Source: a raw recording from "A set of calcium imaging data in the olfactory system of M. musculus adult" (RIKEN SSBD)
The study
The authors use in vivo two-photon GCaMP imaging in adult mice to record olfactory sensory neurons, their axon terminals in glomeruli, and mitral/tufted cells, comparing activity during nasal airflow (natural breathing, artificial sniffing or continuous flow) and during odors at several dilutions.

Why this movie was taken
It is one of a series of short scans of the dorsal olfactory bulb in an anesthetized mouse, showing mitral/tufted cell dendrites in glomeruli with GCaMP3 (brighter when calcium rises). No odor is listed; sniff times and airflow condition are unknown. Both panels show the same 509 x 56 µm strip, 0.66 µm per pixel, enlarged 3x. Top: fluorescence in gray, fixed contrast, gamma 0.8, lightly smoothed; the brightest areas display as flat white. Bottom: dF/F against the whole-movie mean (5 µm blur, offset not subtracted): black no change, red +12%, yellow +32%, white +60% or more, blue -10%, cyan -20%. 120 frames, 0.061 s apart, 0.0 to 7.3 s. No motion or bleaching correction, so drift or fading can appear as dF/F. The baseline includes any activity. No structure is labeled. The recording was not selected for its content and may be uneventful.

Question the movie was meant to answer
Without a listed odor, does calcium in mitral/tufted cell dendrites change over time, and if so where and with what timing?

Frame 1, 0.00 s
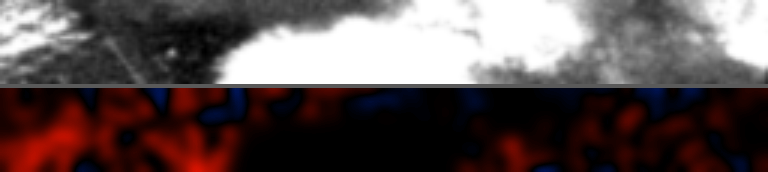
Mitral and tufted cells, the output neurons of the olfactory bulb, each send an apical dendrite into a glomerulus, where it branches into a tuft and receives glutamate from sensory axons that share one odorant receptor. Local periglomerular and short-axon cells shape that input. Excitation opens calcium channels and NMDA receptors in the tuft, and GCaMP3 brightens as calcium rises, lagging and smoothing the electrical activity. In other work, airflow alone drives sensory axons in about half of glomeruli [PMC13116878], and tufted and mitral cells lock to breathing without odor [PMC7378796]. With no odor listed, this scan can ask whether dendrites stay quiet, fluctuate or pulse together.

The intensely fluorescent mass is about 140 µm wide, nearly twice the median glomerulus of 78 µm [PMC12686850], so it is probably more than one glomerulus, or other strongly fluorescent tissue near the surface. Its core lacks even the speckle of photon noise, so the recording is probably clipped there and cannot report calcium. The dimmer surroundings include thin processes, probably dendrites, and a round spot about 6 µm across, more likely a dendrite seen end-on than a mitral or tufted cell body. The fibrous flank averages about 3% above its movie mean, in patches up to about 10%, and the far flank about 1%. That could be residual calcium, but noise, slight movement or later fading would look similar.

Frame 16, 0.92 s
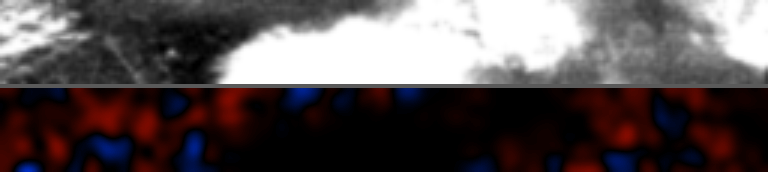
A small patch of dim neuropil between the fibers and the thin process, which is probably a dendrite, brightens at about 0.18, 0.49 and 0.80 s. This is a candidate for sniff-paced calcium in mitral and tufted cell dendrites: the spacing falls within the 2 to 4 breaths per second reported for anesthetized rodents [PMC7378796], and the gains, averaging about 2 to 5% over the patch, rise and fall within a few frames as GCaMP3 can. Three peaks in a noisy area do not yet establish a rhythm.

Both flanks also decline together: the fibrous flank falls from about 3% above average to roughly 1% by 0.6 s, and the far flank stays about 1% up. Bleaching, settling of the excitation or a slight focus shift fits a decline shared by separate regions better than calcium clearing from all dendrites at once. The smaller patches elsewhere, which last one or two frames without following the visible processes, are mostly photon noise. The tufts in the dense mass cannot be read, because their signal is clipped and would look flat whatever their calcium did.

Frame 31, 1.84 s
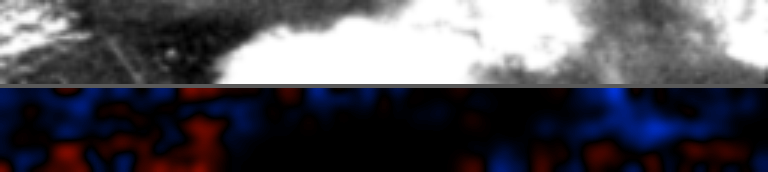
The dim patch between the fibers and the thin process keeps brightening in short bursts. It dips about 4% below average at 1.04 s, peaks about 5% above at 1.23 s, and has a weaker peak near 1.47 s. These times fit the roughly 0.35 s spacing of the earlier peaks, so sniff-paced dendritic calcium in this patch gains some support.

The wider neuropil behaves differently. Both flanks dip together at 1.04 s, lie 1 to 2% above average from 1.16 to 1.23 s, then cross below within one frame at 1.29 s and mostly stay there. In other cells GCaMP3 transients decay over about 220 ms [PMC4630588], so a step this fast cannot be calcium leaving dendrites everywhere. Regions hundreds of micrometers apart change by a similar percentage along the same scan lines, which points to a brief change in excitation or detector gain. The thin process and the round spot do not brighten as units. The dense mass remains clipped and says nothing about its tufts.

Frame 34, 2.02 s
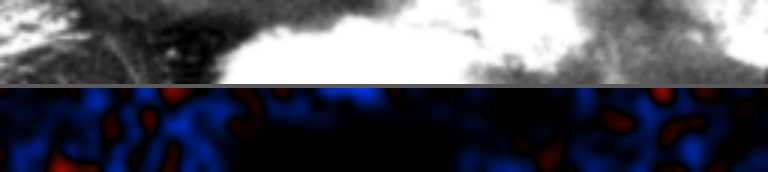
The dim patch beside the thin process peaks again at 1.90 s, about 2% above average, and is below average by 2.02 s. It arrives about 0.43 s after the weak 1.47 s peak and two 0.35 s cycles after the strong one at 1.23 s, so a sniff-paced input to dendrites there remains possible, although this pulse is weak.

Elsewhere there is no calcium response to describe. The fibrous flank as a whole sits at its average until 1.96 s and drops about 1.5% by 2.02 s, while the far flank already drops about 2% at 1.96 s. Shared flicker of excitation or gain, plus photon noise, accounts for this. The thin process, probably a dendrite, does not brighten along its length, and its slight bend at 2.02 s is smaller than half a micrometer, within frame-to-frame noise. The tufts in the dense mass cannot be assessed because their signal is clipped.

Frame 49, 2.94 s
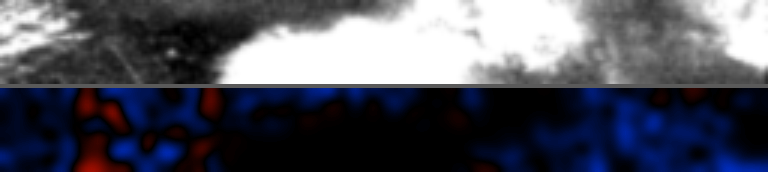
The dim patch between the fibers and the thin process now pulses clearly against its surroundings. From a deep trough near 2.15 s it flickers weakly at 2.27 s, rises to about 3% above average at 2.58 to 2.64 s, falls back, and rises again by about 3% at 2.88 s. At 2.94 s it is still up while the far flank is about 2.4% down. A local change with this timing fits calcium in dendrites driven by successive sniffs, and it cannot come from the flicker shared by the whole scan.

The rest of the neuropil gives weaker evidence. The fibrous flank averages about 2% above its mean at 2.58 s and stays slightly up to 2.76 s, partly because it contains the pulsing patch. The far flank rises by less than 1% at 2.58 s, then falls. Changing excitation or gain explains their common part, since dim and brighter tissue change by a similar percentage. The thin process keeps its position and course. The dense mass is clipped and gives no information.

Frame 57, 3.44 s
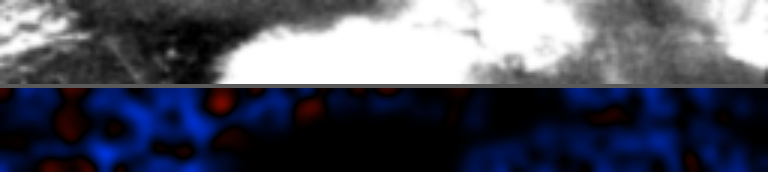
The dim patch beside the thin process pulses once more, about 2.4% above average at 3.19 to 3.25 s after a trough at 3.07 s, and sinks to nearly 3% below by 3.44 s. It follows the 2.88 s pulse by about 0.3 to 0.35 s, close to the earlier spacing, so input to dendrites paced by breathing is increasingly plausible there.

Both flanks also lift by about 1% on average at 3.25 s, but this wider lift collapses within one frame and both are about 1 to 2% below average from 3.31 to 3.44 s. A fall that fast in regions far apart is not GCaMP3 releasing calcium, and it fits the shared flicker of excitation or gain. The local patch and the shared flicker therefore overlap in time here, which makes this pulse less clean than the previous ones. The round spot does not stand out. The tufts in the dense mass remain unreadable because their signal is clipped.

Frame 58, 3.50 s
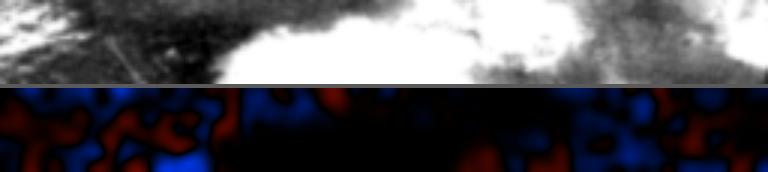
The dim patch beside the thin process is still slightly below average, recovering from about 3% down to 1% down in one 0.06 s frame. It is at the low point between pulses, and one frame cannot show whether dendritic calcium is rising.

Both flanks recover by about 1.5% in the same frame. GCaMP3 can rise in about 60 ms [PMC4630588], so speed alone would not exclude calcium, but an equal step in two regions hundreds of micrometers apart fits the shared flicker of excitation or gain better. Part of the thin process, probably a dendrite, gains while another part stays below average. The round spot cannot be separated from the dim tissue around it. The dense mass is clipped, so an input to its tufts from the sensory axons would not show.

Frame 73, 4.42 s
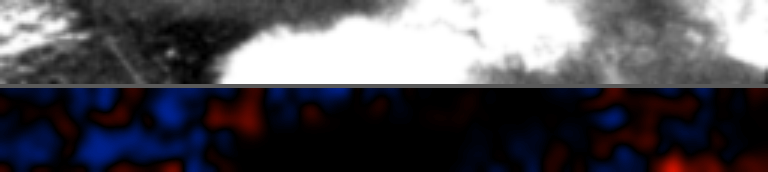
The dim patch between the fibers and the thin process continues its pulses, weakly at 3.68 s and more strongly at about 4.05 and 4.36 s, when it is roughly 2 to 4% above average. At 4.29 s it is already up while the two flanks average nearly 2% below, and at 4.36 s it stands out alone. This locality and the roughly 0.35 s beat fit calcium in a group of dendrites receiving input at each sniff. The weak pulse at 3.68 s shows that the response varies from cycle to cycle or is close to the noise.

The wider neuropil shows no such beat. Both flanks are about 1% below average at 3.80 s, briefly about 1.5% above at 4.11 s, and back near average one frame later, as expected from shared flicker of excitation or gain. The thin process does not brighten as a whole and the round spot does not stand out. At 4.42 s a small far-flank patch gains up to 10%, but it must persist to suggest local dendritic activity. The dense mass remains clipped.

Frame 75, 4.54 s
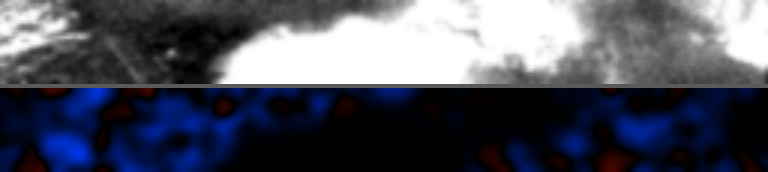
The dim patch beside the thin process drops about 3% below average in both frames, the trough expected after its pulse at 4.36 s if dendritic calcium there follows breathing. The whole fibrous flank reaches about 2.6% below average at 4.54 s and the far flank about 1.4%, so part of this trough belongs to the flicker shared by the scan.

The small far-flank gain at 4.42 s fails the persistence test: it is gone by 4.48 s, too quickly for GCaMP3 calcium release, so it gives no support for local dendritic calcium. A different patch of neuropil, between the dense mass and that site, gains by about 5% at 4.48 s and is below average by 4.54 s, so photon noise is again the likelier source. Inhibition by local interneurons could lower dendritic calcium, but not in two distant regions within one frame, and the thin process does not dim as a unit. The tufts in the dense mass are clipped and unreadable.

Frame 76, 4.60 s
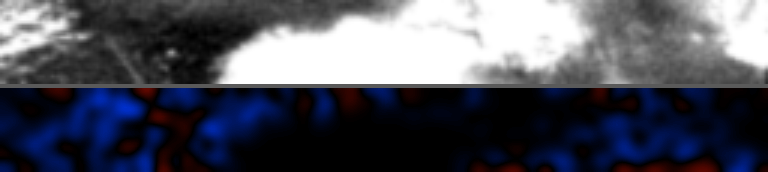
The mitral and tufted cells give no clear event in this frame. The dim patch beside the thin process is still about 2% below average but recovering, between pulses, and both flanks remain 1 to 2% below average together, as the shared flicker of excitation or gain would leave them.

A branching gain of less than 5% appears in the dark tissue around the round spot. The spot is probably a dendrite seen end-on, and the gain extends well beyond it. The thin process, probably a dendrite, gains only over a short stretch, so neither structure responds as a unit and photon noise remains likelier. The far flank has a similar weak gain along the scan edge near a pale process. Following the edge rather than the process suggests noise or slight tissue movement. The clipped dense mass cannot show whether its tufts are active.

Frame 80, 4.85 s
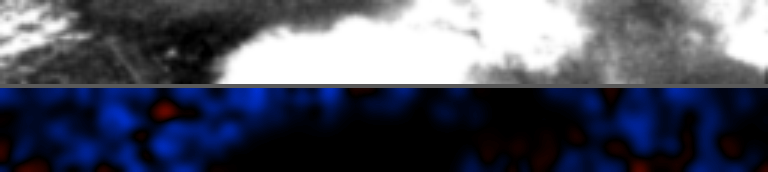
The dim patch beside the thin process rises about 1% above average at 4.66 s, stays slightly up through 4.72 s, and falls nearly 3% below by 4.85 s. The peak is weak but comes about 0.3 s after the one at 4.36 s, near the earlier beat, and it occurs while the fibrous flank as a whole stays below average. Weak sniff-paced calcium in the dendrites of this patch therefore remains the best reading.

The far flank averages only about 1% above its mean at 4.72 s, then both flanks are about 1% down at 4.78 s and 2% down at 4.85 s. This fast common fall fits shared flicker of excitation or gain rather than calcium clearance. One far-flank patch lasts two frames, yet its center shifts and it is below average at 4.78 s, so it does not pass as a dendritic transient. The thin process, probably a dendrite, never gains along its whole length. The dense mass remains clipped.

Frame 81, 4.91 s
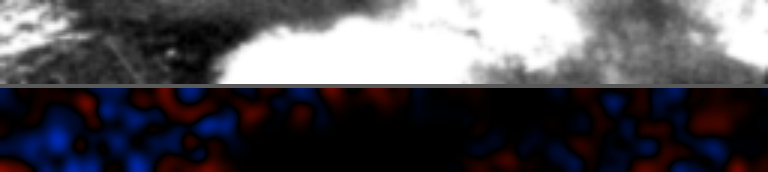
The mitral and tufted cells show no clear calcium event. The dim patch beside the thin process is still about 2% below average, between pulses, although it has begun to recover. Both flanks climb by about 1.8% within one 0.06 s frame, to just below average. Because the far flank and the fibrous flank move together, this is better explained by the shared flicker of excitation or gain than by inhibition lifting from dendrites everywhere at once.

Much of the fibrous neuropil, including most of the thin process that is probably a dendrite, remains below average. A small gain in the dark tissue near the round spot spreads into a weak arc that does not outline it, so it gives no evidence that a cell is firing. The far flank gains about 4% in one patch, which would need to persist to suggest local dendritic activity. The dense mass is clipped and tells nothing about its tufts.

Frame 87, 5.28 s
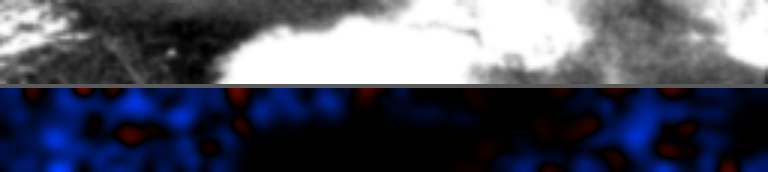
The dim patch between the fibers and the thin process makes another clear pulse. It sits 2 to 3% above average from 4.97 to 5.09 s, then falls to more than 4% below by 5.21 s. The pulse is centered about 0.35 s after the weak one at 4.66 to 4.72 s, so the beat continues, and the fibrous flank around it is close to average. Dendrites in this patch probably received another sniff-paced input.

The later fall is not purely local. Both flanks drop about 2% below average at 5.21 s and stay there at 5.28 s, with the dim tissue above the mass also low. Inhibition of many dendrites could lower calcium this widely, but so fast a drop in separate regions, by a similar percentage in darker and brighter tissue, fits a shared fall in excitation or gain. The far-flank patch from 4.91 s spreads into a strip at 4.97 s and is largely gone by 5.03 s, so it is not a convincing dendritic transient. The thin process and the round spot do not change as units, and the dense mass stays clipped.

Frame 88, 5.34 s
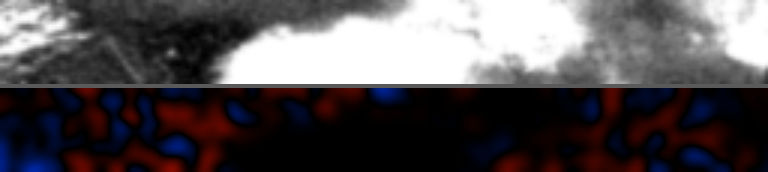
The dim patch beside the thin process climbs from nearly 4% below average to about 1.5% above within one frame, 0.25 to 0.35 s after its last pulse. It is on time for another sniff-paced input to these dendrites, and GCaMP3 can brighten in about 60 ms [PMC4630588].

Most of this jump is shared, however. The fibrous flank rises by about 3% and the far flank by more than 2% in the same frame, ending just above average, so a rebound in excitation or gain probably carries much of the patch with it. The outer edge of the fibrous area stays low. The round spot lies beside or within a below-average patch while dark tissue around it gains, and the thin process, probably a dendrite, gains only in part, so neither gives evidence of its own calcium rise. The clipped dense mass cannot be assessed.

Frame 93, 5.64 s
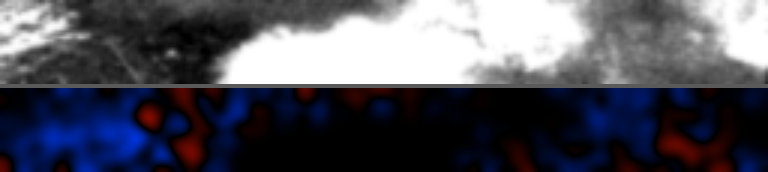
The dim patch beside the thin process sinks from near average at 5.40 s to about 4% below at 5.58 to 5.64 s, the trough between pulses. The surrounding fibrous flank is near average at 5.58 s, so this drop is partly local, as expected when calcium clears from dendrites after an input.

The tissue around the round spot does the opposite. It is below average at 5.34 s, averages roughly 1 to 3% above from 5.40 to 5.58 s, and falls back by 5.64 s, when only narrow gains beside the spot remain. A shared change in excitation or gain cannot explain this difference, and 0.2 s is plausible for weak GCaMP3 calcium in a dendrite seen end-on. However, the gain changes shape, extends beyond the spot and is no larger than the spot's ordinary frame-to-frame scatter, so noise in very dark tissue explains it as well.

Both flanks reverse between frames, the fibrous one reaching 2% below average at 5.64 s. The dense mass is clipped and shows nothing of its tufts.

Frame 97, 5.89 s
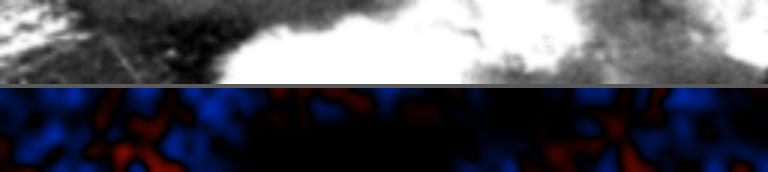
The dim patch between the fibers and the thin process gives its strongest sustained pulse. It jumps from about 4% below average to 4 to 5% above at 5.71 s, holds through 5.83 s, and is back near average at 5.89 s. It comes about 0.35 s after the rise at 5.34 s and begins at 5.71 s, while both flanks as a whole are still near average. Dendrites in this patch therefore probably received another sniff-paced input, strong enough for their calcium to stay up for three frames.

The end of the pulse is contaminated. By 5.83 s both flanks and the dim tissue above the mass average about 1% above their means, and by 5.89 s both flanks have dropped about 1% below. That shared collapse, a fall in excitation or gain, makes the patch seem to lose its signal faster than GCaMP3 normally would.

Tissue at and just below the round spot is below average at 5.71 and 5.77 s, so its earlier weak gain left no smooth decay. The dense mass stays clipped.

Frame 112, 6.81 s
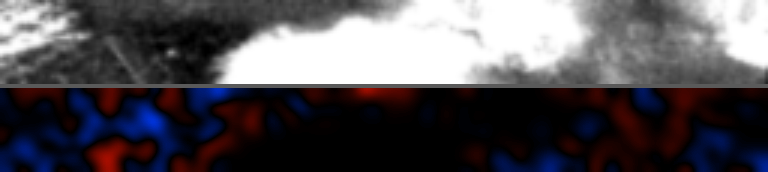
The pulsing patch of dendrites beside the thin process weakens, then recovers. It barely reaches its average at 6.07 s, drops about 5% below by 6.26 s, shows no clear peak near 6.45 s where the 0.35 s beat would place one, and rises again by about 2.5% at 6.75 to 6.81 s. A weak or skipped response fits input that varies from one sniff to the next, although noise could hide a small pulse.

The far-flank neuropil averages only about 0.7% above its mean from 6.01 to 6.81 s, smaller than in the first second, and reverses to nearly 1% below at 6.53 s. Its gain is therefore neither sustained nor strong enough to be a convincing calcium episode. The fibrous flank averages about 0.5% below.

The rim of the dense mass also gains about 1% from 6.20 s, clearest along its upper border at 6.63 s. The tissue has crept by roughly 0.1 to 0.2 µm since the start, and across an edge this steep such a shift is enough to raise the rim by that much. The core is clipped, so its tufts cannot be compared.

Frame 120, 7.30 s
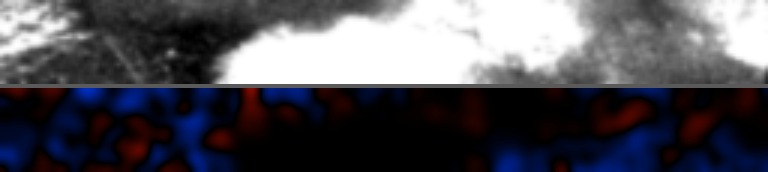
The dim patch beside the thin process ends its pulse at 6.87 s, about 2% above average with a bright point near 10% against the process, drops nearly 4% below at 6.93 s and peaks once more near 7.18 s. Over the whole scan it brightens about every 0.35 s, near 2.85 times per second, within the breathing range of anesthetized rodents [PMC7378796]. Calcium in mitral and tufted cell dendrites, driven by airflow at each sniff, is the likeliest cause. Breathing-related movement in depth is possible, but neighboring structures do not pulse as strongly.

The far flank reverses from frame to frame, about 1% below average at 6.93 and 7.12 s, 1% above at 7.18 s and below again by 7.24 s, without the smooth decay of a calcium transient. The rim of the dense mass loses its weak gain abruptly at 6.93 s and then hovers near its average, which fits slight movement of a steep edge better than dimming GCaMP3. The thin process as a whole is not clearly active, and the clipped mass leaves its tufts unknown.

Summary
Mitral and tufted cells extend apical dendrites into glomeruli, where sensory axons excite their tufts, local interneurons shape that input, and GCaMP3 reports the resulting calcium. One patch of dim neuropil, at least 34 µm wide and cut off by the scan edge, lies between the fibers and the thin process and brightens about every 0.35 s (2.85 per second) throughout the scan. It swings by about 2% above and below its mean, clearest near 1.23, 2.58, 2.88, 4.36, 5.03 and 5.77 s and weak or absent near 6.1 and 6.45 s. Sniff-paced input to its dendrites is the likeliest cause. The rest of the dim neuropil on both flanks opened about 1 to 3% above average, declined by about 1.3 s, then rose and fell by 1 to 2% together, too fast for GCaMP3 decay. The dense mass, probably more than one glomerulus or other strongly fluorescent tissue, was clipped in the recording, so its flat signal says nothing about its tufts. The probable dendrite and the round spot showed no clear response of their own.

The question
Yes, in one place. Without a listed odor, a patch beside the thin process changes rhythmically at 2.85 per second, keeping the same phase from start to end. Anesthetized rodents breathe 2 to 4 times per second, and mitral and tufted cells lock to breathing without odor in other work [PMC7378796]. The patch is above its mean at 0.00, 2.94 and 5.34 s, below at 4.60 s, and near it at 7.30 s. Sniff times were not recorded here, so the pacing is inferred. Elsewhere the dim neuropil shows no significant rhythm or lasting local event, and the dense mass cannot answer because it is clipped. The far-flank gain after 6 s averages under 1% and reverses within single frames, so it is not a convincing response.

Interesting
1. The pulsing patch is local and in step from cycle to cycle, and two other scans of the series pulse at nearly the same rate in local areas. I am fairly confident that it is breath-linked, and moderately confident that it is dendritic calcium. The tissue shifts sideways by only about 0.05 µm at this rate, far too little to explain it, but movement in depth remains possible. Recording respiration, switching to continuous airflow, blocking the nostril, and imaging a calcium-insensitive dye would test it.

2. Both dim flanks flicker together along the same scan lines, lose that similarity within about 50 ms, and change by a similar percentage in darker and brighter tissue. I am fairly confident that this is changing excitation or detector gain and not dendritic calcium. Monitoring laser power and scanning a fluorescent slide would show whether it comes from the microscope.

3. A dark zone persists between the dense mass and the thin process. It may hold unlabeled periglomerular cells around a glomerulus, or a blood vessel. The gap itself is certain within this plane, but its identity is a guess. A depth stack with an intravascular dye, followed by staining for periglomerular cell markers, would identify it.

